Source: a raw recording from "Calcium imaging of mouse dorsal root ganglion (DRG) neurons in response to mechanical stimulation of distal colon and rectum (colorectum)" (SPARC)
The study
The authors stimulate the colorectum mechanically and chemically and image sensory neurons in the attached DRGs, to characterize colorectal afferents and map where they lie in thoracolumbar and lumbosacral ganglia.

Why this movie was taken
It is one recording of many, not chosen for what it shows, and may be uneventful. It shows a live ex vivo T13 ganglion still connected to the colorectum (mouse 20200124, female, 14.8 weeks, saline group). VGLUT2 sensory neurons express GCaMP6f (brighter when calcium rises); only a small share of a ganglion's neurons serve the colon. The stimulus, read from the file name, is probably graded distension (steps from 15 to 60 mmHg); onset times are not recorded. Top: widefield fluorescence, reduced in size. Bottom: the same field, aligned, showing each spot's rise over its baseline relative to its surroundings (black none, white 5%), lightly smoothed in space and time. It hides field-wide changes; focus shifts, movement or debris can light it up, and rings or crescents when tissue shifts are probably dust. 175 frames, 0 to about 35 s (timed from this mouse's other recordings); one frame in 12 was kept, so brief events may be missed. Scale not recorded.

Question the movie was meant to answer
Do any neurons in this ganglion change their calcium signal during the recording, and if so which, when and for how long?

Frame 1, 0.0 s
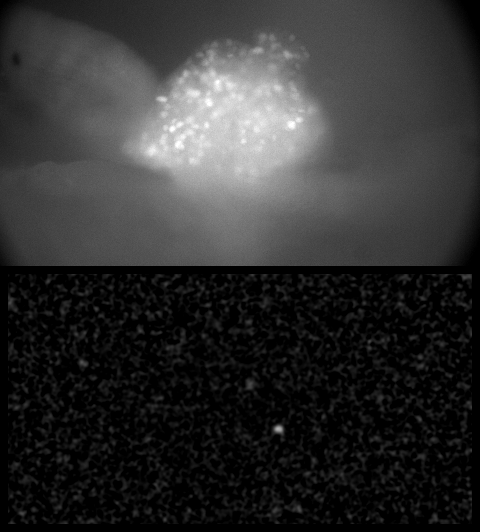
This is a living T13 dorsal root ganglion, a cluster of sensory cell bodies, still wired to the colorectum. Each neuron sends one axon branch to the periphery and one to the spinal cord. When distension stretches the gut wall, mechanically gated channels in colonic endings depolarize them, and spikes travel toward the cord, also invading the soma in the ganglion. There, voltage-gated calcium channels open and GCaMP6f brightens, then dims over a second or so as calcium is cleared. The experiment asks which few of these cells serve the colon.

The VGLUT2 neurons stand out as many round somata over a hazy glow from deeper cells, and the paler tissue beside the ganglion is probably nerve or root. Resting brightness differs between cells, which reflects expression, depth and focus as much as calcium, so the brightest are not necessarily active.

Nearly the whole population sits at baseline. One compact, soma-sized spot near the ganglion's lower margin is already raised by a few percent, with a much fainter one nearer the centre. The first is probably a neuron with elevated calcium, either spontaneously firing or already driven. With no earlier frames or stimulus time, its onset and cause are unknown, and a small focus shift remains possible.

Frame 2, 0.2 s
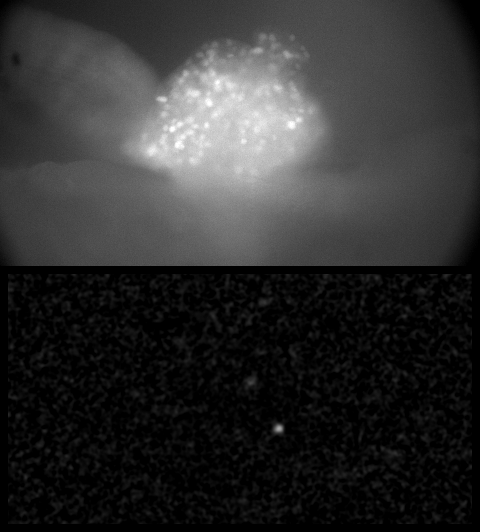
The neuron near the ganglion's lower margin keeps its calcium raised: its compact spot stays in the same place at about the same strength of a few percent over baseline, while nearly all its neighbours remain at rest. That argues against a random flicker, but 0.2 s is short compared with the time a sensory soma needs to clear calcium, and the signal is smoothed over time. The cell could therefore still be firing, or just be holding calcium from spikes fired before the recording began.

The fainter patch nearer the centre also persists, only just above the noise. It may be a weakly active or deeper, out-of-focus neuron, though a slight focus change could look the same. No new cell has clearly joined, so nothing here yet points to a distension response spreading through colonic afferents.

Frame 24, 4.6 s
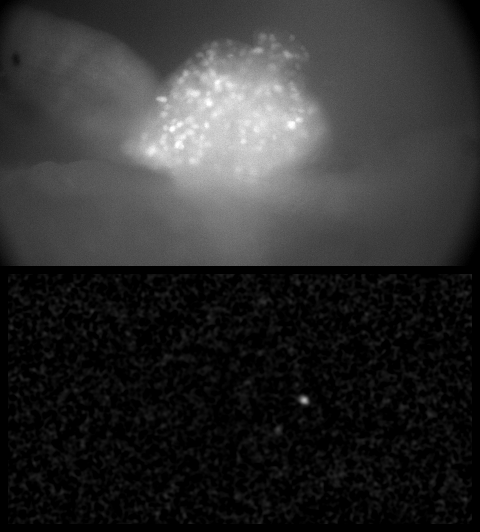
A second neuron, on the flank of the ganglion opposite the pale root-like tissue, has just fired or begun to: its calcium is near rest at 3.8 s and about 3% above baseline by 4.6 s. A rise this fast, confined to one soma, fits a short burst of spikes opening voltage-gated calcium channels, and is hard to explain by a focus shift, which would affect its neighbours too. A rise of about 1% in the same soma at 3.2 s, modestly above noise, was probably a smaller, earlier discharge.

Meanwhile the neuron near the lower margin dims steadily from 3% to about 1%, and the central patch fades almost to background. Similar DRG somata clear GCaMP6f signal within 1 to 2 s of a spike (PMC6513768), so a decline lasting several seconds probably means firing that is slowing down, although slower clearance after a long train, or drift, could contribute. The two cells are out of step, so a shared distension trigger is not evident.

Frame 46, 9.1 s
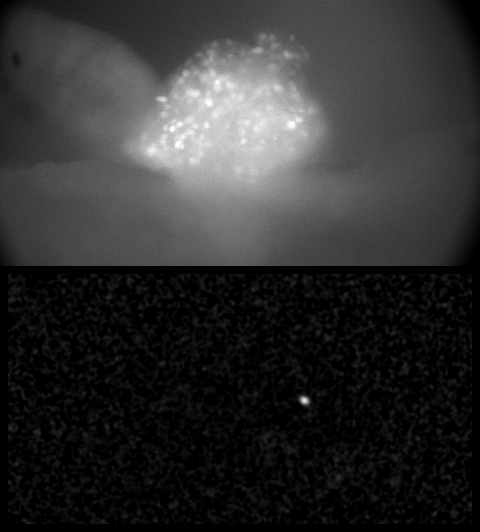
The flank neuron fires repeatedly, while the rest of the visible ganglion stays nearly quiet. Its calcium falls below 1% by 5.4 s, climbs through 6.0 s to its strongest level so far at 6.8 s (about 5% or more), falls to just over 1% by 8.2 s, and is back near 4% at 9.1 s. Each transient is probably a single spike or short burst, with much of the calcium extruded or buffered within about a second and a half. The cell does not fully reset before the next discharge, so successive transients partly ride on one another. This recurrence makes the small 3.2 s rise more believable as an earlier discharge. The high points lie roughly 2 s apart, but sampling is too sparse to call it a rhythm.

The lower-margin neuron is now lost in the noise. A faint signal near the ganglion's centre at 8.2 s reaches only the noise level, so no other cell clearly joins. Repeated firing could reflect a colonic afferent driven by distension or gut contraction, or spontaneous discharge. Rhythmic motion is less likely because neighbouring somata do not change.

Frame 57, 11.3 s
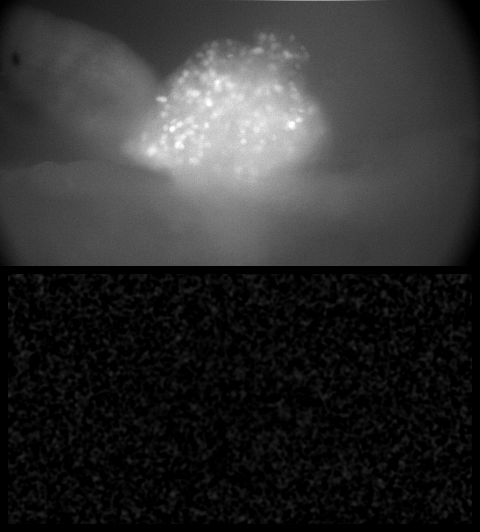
The flank neuron pauses and clears its calcium. Its signal falls smoothly from nearly 4% at 9.1 s through 9.5 and 9.9 s, is faint by 10.5 s, and is lost in the noise by 10.9 s. This gradual fall with no visible rebound fits pumps and buffers removing calcium while no new spikes arrive. In similar DRG somata GCaMP6f returns to baseline within 1 to 2 s of a spike (PMC6513768), which matches.

The earlier high points, at 4.6, 6.8 and 9.1 s, would predict another near 11.3 s, but the soma is still at rest then. That weakens the idea of a steady 2 s rhythm; irregular firing, or a drive that has faded, fits better, though a brief small transient could fall between kept frames.

A small spot near the ganglion's centre rises to about 1% at 9.9 to 10.1 s, at the same site as the faint 8.2 s signal. That repeat favours a weak discharge in one neuron over noise, though it is only just above background. Otherwise the visible population is silent, so no shared distension response has appeared.

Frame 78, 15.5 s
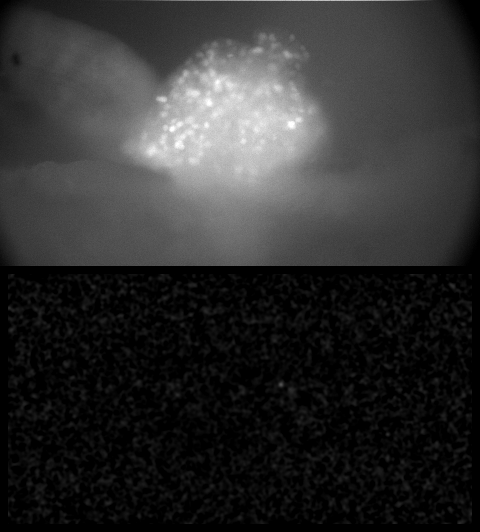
The flank neuron fires two more small discharges. Its calcium rises to about 2% near 11.9 s and is gone by 12.7 s, then rises again to about 1.5% near 14.7 s and is already fading at 14.9 s. These smaller, briefer transients probably reflect one or a few spikes, each admitting less calcium than the earlier discharges and clearing within a second. Intermittent, weakening firing fits better than sustained drive, though sparse sampling may miss peaks.

By 15.5 s the flank neuron is back in the noise, and a different, more compact spot deeper in the ganglion has reached about 1%. It has built up gradually from near 13 s rather than jumping in one frame, so a local shift is unlikely, and it is probably another neuron beginning to fire at a low rate. A still fainter patch lies between it and the flank neuron and may be a third cell. Nearly all other visible neurons stay at baseline, so no broad distension response has emerged.

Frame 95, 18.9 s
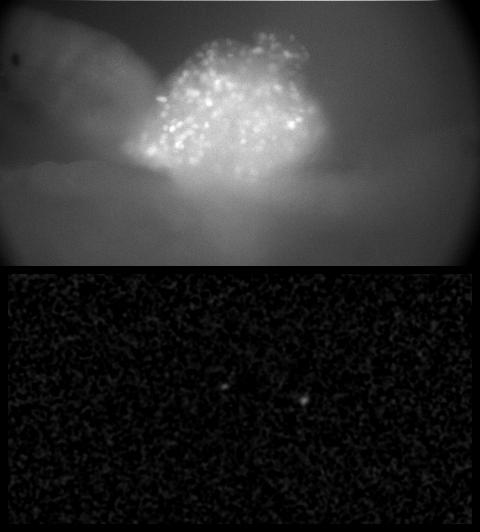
Three neurons now show calcium rises at different times, so activity is spreading to more cells without becoming synchronous. The compact deeper neuron crests at about 1.4% near 16 s, is still near 1% at 16.9 s, and fades slowly into the noise by about 18.5 s. A rise and fall lasting some five seconds in all looks like sparse firing that slows, since single transients in the flank neuron clear much faster.

A neuron near the ganglion's centre is detectable by 17.7 s, about 1.4% up at 18.5 to 18.7 s, and slightly dimmer by 18.9 s. It is not the source of the earlier central signals: the patch at the start and the small spot at 9.9 s both lie one to two cell widths away, so they are probably other cells. The flank neuron rises to about 1% at 17.9 s, dips, then reaches nearly 2% by 18.9 s, so it keeps firing, still well below its early peaks.

These staggered onsets could reflect afferents with different distension thresholds, or independent spontaneous firing. Without a stimulus time, the movie cannot separate them, and most visible neurons stay at rest.

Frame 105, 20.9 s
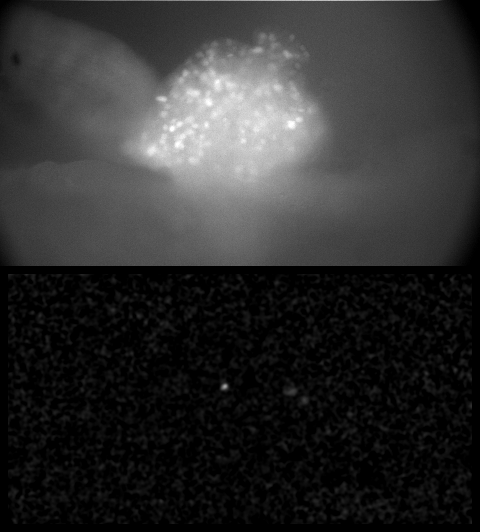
A new neuron joins between the flank cell and the compact deeper one. It rises from about 1% at 19.3 s to about 2% at 20.3 s and then falls. Its centre lies about one cell width from the compact deeper neuron, which is now silent, so these are probably two neurons rather than one that fired again.

The flank neuron clears its 18.9 s transient by about 19.9 s, fires again by 20.5 s and is already dimming at 20.9 s. The new cell brightens while the flank cell dims, which a shift might mimic, but the tissue is essentially still and both are raised at 20.3 to 20.5 s as distinct spots, so separate somata are the better reading.

The central neuron behaves differently: instead of resetting, it stays raised throughout and is brighter at 20.9 s, at about 2.4%, than at 18.9 s. More than 3 s of raised calcium probably means spikes arriving faster than pumps can clear each influx, although slower clearance in that cell is possible.

This overlap would fit a shared drive such as distension recruiting several colonic afferents, but unequal timing and the silent majority fit independent firing too.

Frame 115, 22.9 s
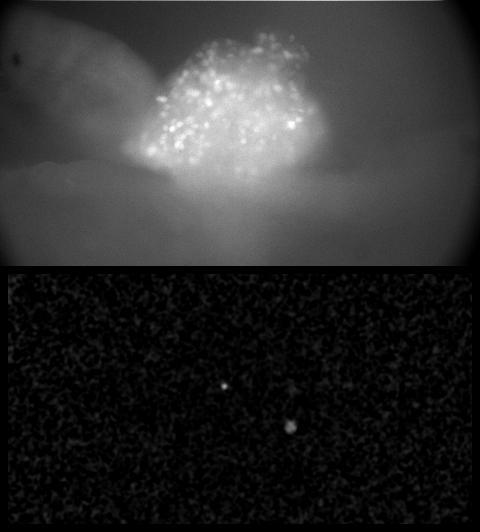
Another neuron is recruited near the ganglion's lower margin: its soma goes from barely above background at 21.9 s to clearly raised by 22.3 s, and is strongest at 22.9 s, about 2% over baseline. Calcium still climbing after the initial jump suggests continued spiking rather than one spike, which would already be decaying. It lies about one cell width from the lower-margin cell that was raised at the start, whose own site stays at rest, so this is a different neuron. The broader spot could mean a larger soma or one slightly out of focus.

The flank neuron fires again, peaking near 21.5 s and clearing by 22.5 s; the neuron between it and the deeper cell peaks around 22.1 s and is fading by 22.9 s. In the previous bout that neuron rose before the flank cell, and here it peaks after it, so the two have separate spike trains with no fixed order. The central neuron remains raised, now for about 5 s, favouring ongoing firing over slow clearance.

Progressive recruitment would suit rising distension pressure reaching different thresholds, but coincident spontaneous activity is still possible.

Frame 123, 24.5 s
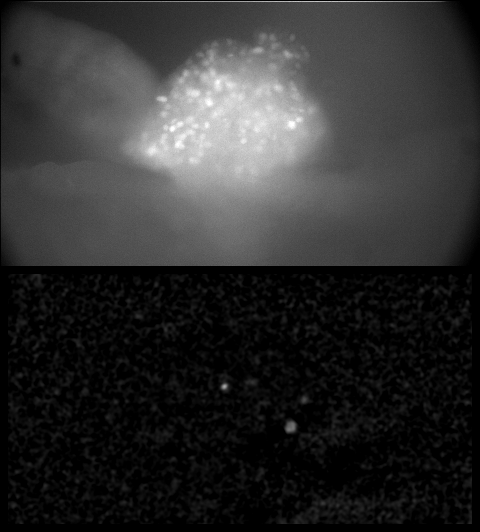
Two neurons now hold calcium high while the intermittent cells pause. The lower-margin neuron keeps its level through 24.5 s, about 2 s after its rise, without the decay expected after one burst. Spikes are therefore probably still arriving about as fast as pumps remove calcium. The central neuron also stays raised, now for nearly 7 s. Such plateaus would suit slowly adapting afferents under maintained stretch, but tonic spontaneous firing is equally possible.

A weak, diffuse patch beside the central neuron, toward the flank, has emerged since about 23 s. It occupies the same place as the central patch that was raised at the start and faded by about 8 s, so it is probably one somewhat deeper or out-of-focus neuron becoming active again. The flank neuron and the cell next to it show no clear transient until 24.5 s, when about 1% appears at the flank neuron.

The tissue also shifts slightly at 24.5 s, with faint streaks and a dark patch beyond the ganglion, so the new flank signal cannot yet be called firing. Gut movement or distension tugging on the nerve could cause that shift, as could simple drift. Both plateaus began before it, so movement did not create them.

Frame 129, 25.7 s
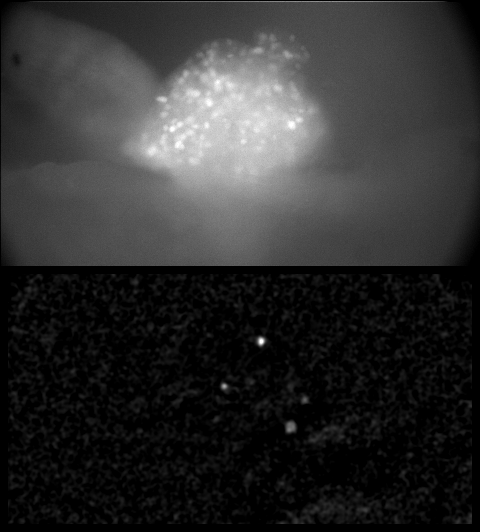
A further neuron is recruited, in the half of the ganglion away from the lower margin. Its calcium is near rest at 25.1 s, about 2% up at 25.3 s and over 4% above baseline by 25.7 s, among the strongest rises so far. Such a steep climb in one compact soma probably reflects a burst of spikes driving calcium entry faster than pumps remove it; a focus shift should not select one cell so sharply, and the tissue had already moved at 24.5 s without lighting it up.

The flank spot stays faint until 24.9 s, brightens at 25.1 to 25.3 s and dims by 25.7 s, so my doubt at 24.5 s can be relaxed: a brief discharge is now likely. The lower-margin neuron holds its plateau and the central one stays raised, perhaps slightly weaker. The diffuse patch outside the ganglion persists, probably tissue shift or defocus rather than neuronal firing.

Adding a cell while others plateau or pulse would suit distension reaching a higher threshold, but independent firing remains possible.

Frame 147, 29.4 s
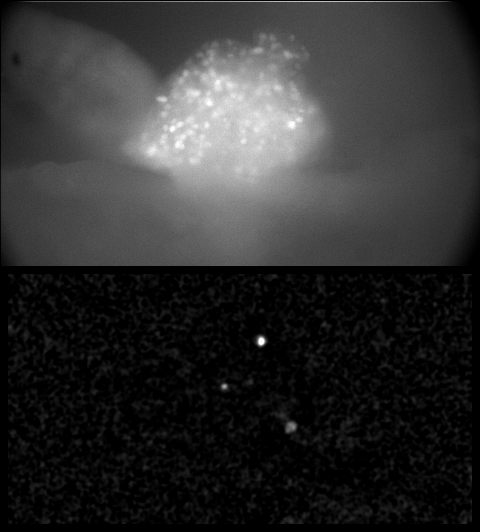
The ganglion's strongest response becomes sustained: the newest neuron brightens further by 26.4 s and stays at or above the 5% display ceiling through 29.4 s. A single burst should have begun to decay over nearly 4 s, so spikes are probably still arriving. In the unclipped fluorescence it crests near 27 to 28 s, and any slow adaptation after that is still too small to be sure of. The lower-margin neuron holds its few-percent plateau for about 7 s, and the central neuron remains raised with small fluctuations, now for nearly 12 s.

The flank neuron fires once more around 26.4 s, is back near baseline by 27.0 s, then shows no clear transient. The neuron beside it gives only faint signals near 27.0 and 28.2 s. Neurons with tonic and intermittent discharge thus coexist, as slowly and rapidly adapting afferents might under held distension, but spontaneous firing remains possible.

The diffuse signal beyond the ganglion fades while all three plateaus persist, so the tissue shift does not explain them.

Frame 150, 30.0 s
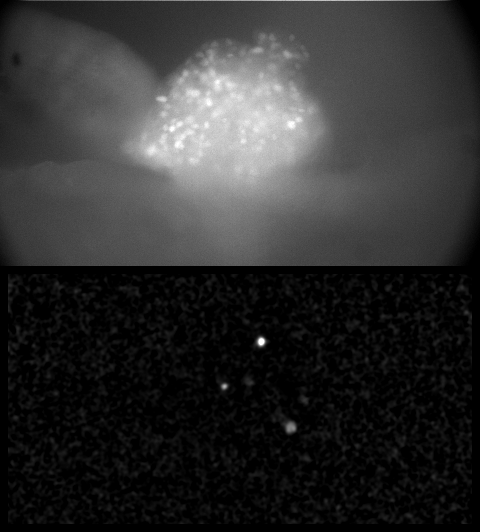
Three neurons keep their calcium raised. The strongest stays at or above the 5% ceiling, which would hide a slow decline, the lower-margin neuron holds its few-percent level, and the central neuron brightens very slightly, within its earlier fluctuations. Since discharges in the flank neuron clear within about a second or two, these plateaus still favour continuing spikes balanced by calcium removal, though slower clearance in these cells cannot be excluded.

The diffuse patch beside the central neuron becomes a little clearer from 29.6 to 30.0 s. It is the site that was also raised at the start, so a deeper soma firing at low rate is the likeliest source. A fainter haze beside the lower-margin neuron persists and could be another out-of-focus cell or scattered light from that neuron. At the flank neuron, a rise of about 1% appears only at 30.0 s, so renewed firing there is not yet established. Most visible neurons remain at baseline, and no new afferent is clearly recruited.

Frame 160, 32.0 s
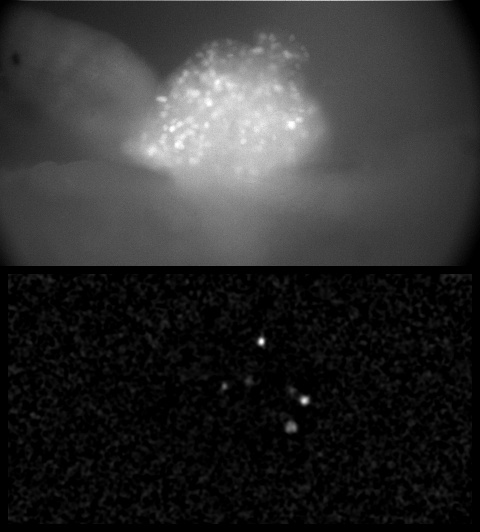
The flank neuron resumes firing after about 5 s with at most one small discharge, while the strongest response is slowly weakening. Its 30.0 s signal peaks near 1% at 30.2 s and fades by 30.6 s, so that was at most a tiny discharge. Calcium then creeps up at 31.4 to 31.6 s and jumps to nearly 4% by 32.0 s, as expected if a few sparse spikes gave way to a burst. The neuron beside it rises to about 1% at the same time, too weak to call firing with confidence.

The strongest neuron drops below the display ceiling by 31.6 s. Its unclipped fluorescence has been declining gently since about 28 s, as slow adaptation of its spike rate would produce. The central neuron dims from nearly 3% at 30.2 s to about 1.5% at 32.0 s, after roughly 14 s raised, so pumps probably now outpace entry there. The diffuse patch beside it brightens to just over 1% by 31 s, so this is not a general dimming, and the lower-margin neuron holds its level.

Weakening here could be adaptation to held distension or falling pressure, but the flank neuron's restart argues against one drive simply ending for all of them. Independent firing remains possible.

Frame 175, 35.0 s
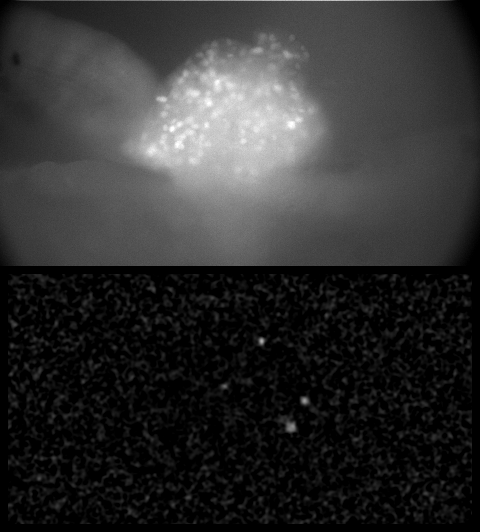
The flank neuron fires its longest bout, then it and the strongest neuron fall steeply together. Flank calcium climbs from nearly 4% at 32.0 s to the 5% ceiling by about 33.0 s and stays there through 34.2 s. Its earlier transients cleared within a second or two, so this probably reflects a prolonged spike train. The strongest neuron fluctuates at 4 to 5% until 34.2 s, by then well below its 27 to 28 s crest, so its slow decline was already under way. Both weaken by 34.6 s and reach about 2.5% by 35.0 s, as expected if spiking slows and pumps overtake calcium entry. The final frame is noisier, so its exact levels are less certain.

The lower-margin neuron holds its plateau, now for over 12 s, while the central neuron and the patch beside it remain weakly raised. The neuron next to the flank cell reaches about 1% from 32.2 to 33.6 s, then fades.

The paired fall could mark dropping pressure or a passing contraction, but the strongest neuron's earlier decline and the persistent lower-margin response argue against a simple shared offset. About eight neurons changed their calcium, in staggered bouts or plateaus; without stimulus times, colonic drive remains unproven.

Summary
Spikes from peripheral endings invade DRG somata and open calcium channels, so GCaMP6f brightens until pumps and buffers clear the calcium. Here about eight neurons changed in a mostly quiet T13 ganglion. An early lower-margin soma was raised at 0 s and faded by about 6 s. A weaker, diffuse soma near the centre was raised until about 7 s and again from 23 s to the end. The flank neuron pulsed throughout, with peaks near 4.6, 6.8, 9.1, 11.9 and 14.7 s, bouts from 18 to 22 s and 24.5 to 26.5 s, and its longest from 32 to 34 s. A compact deeper neuron rose from about 13 to 18.5 s. A separate neuron between it and the flank fired around 19.3 to 22.5 s and weakly later. The central neuron rose by 17.7 s and stayed raised, weakening after 30 s. A second lower-margin neuron plateaued from 22.3 s to the end. The strongest neuron rose at 25.1 to 25.7 s, crested near 27 to 28 s, declined slowly, then fell steeply after 34.2 s. A possible ninth cell near the centre barely left the noise at 8.2 and 9.9 s.

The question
Yes: which cells changed, when and for how long are largely answered. The 0 s frame shows the early lower-margin cell, 11.3 s the quiet state, 20.9 s the central, flank and in-between neurons, 29.4 s three plateaus, and 35.0 s four cells clearly raised. Flank transients mostly lasted 1 to 2.5 s; plateaus lasted from 9 s to over 17 s. The early cells' onsets and the ends of the late responses fall outside the movie, and short events may have been missed.

Whether these are colonic afferents is not answered, because no stimulus time is known. In related work on L5 to S1 ganglia, distension steps lasted 5 s each (PMC6513768), so staggered recruitment would suit graded pressure. However, the flank neuron pulses irregularly in five other recordings from this ganglion, three of them with shear instead of distension. Its pulses therefore do not identify distension; ongoing discharge, or a response to both stimuli, fits better.

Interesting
1. Pulsing and plateauing neurons coexist. They could be rapidly and slowly adapting mechanosensory classes, or cells that clear calcium differently. Summation is expected above about 0.5 spikes per second in such somata (PMC6513768), so plateaus need not mean fast firing. The patterns are clear; the classes are a guess. Repeated pressure steps with a synchronized pressure trace, plus single-fibre recording, would test this.

2. The active somata lie in the central and far parts of the ganglion, while the many bright cells beside the root-like tissue stayed silent. This could reflect clustering of neurons by target, but about eight cells in one focal plane make it weak evidence. Retrograde tracing from the colon, mapped over several ganglia, would test it.

3. The flank neuron and the neuron beside it were often active in the same seconds, but neither consistently led, and the flank neuron fired alone for the first half. They might share a stimulus. Coupling through satellite glia is less likely: dye passed from none of 148 neurons in 3-month-old mice, close to this animal's age (PMC9916822). Full-rate imaging with cross-correlation, then gap-junction block, would test it.

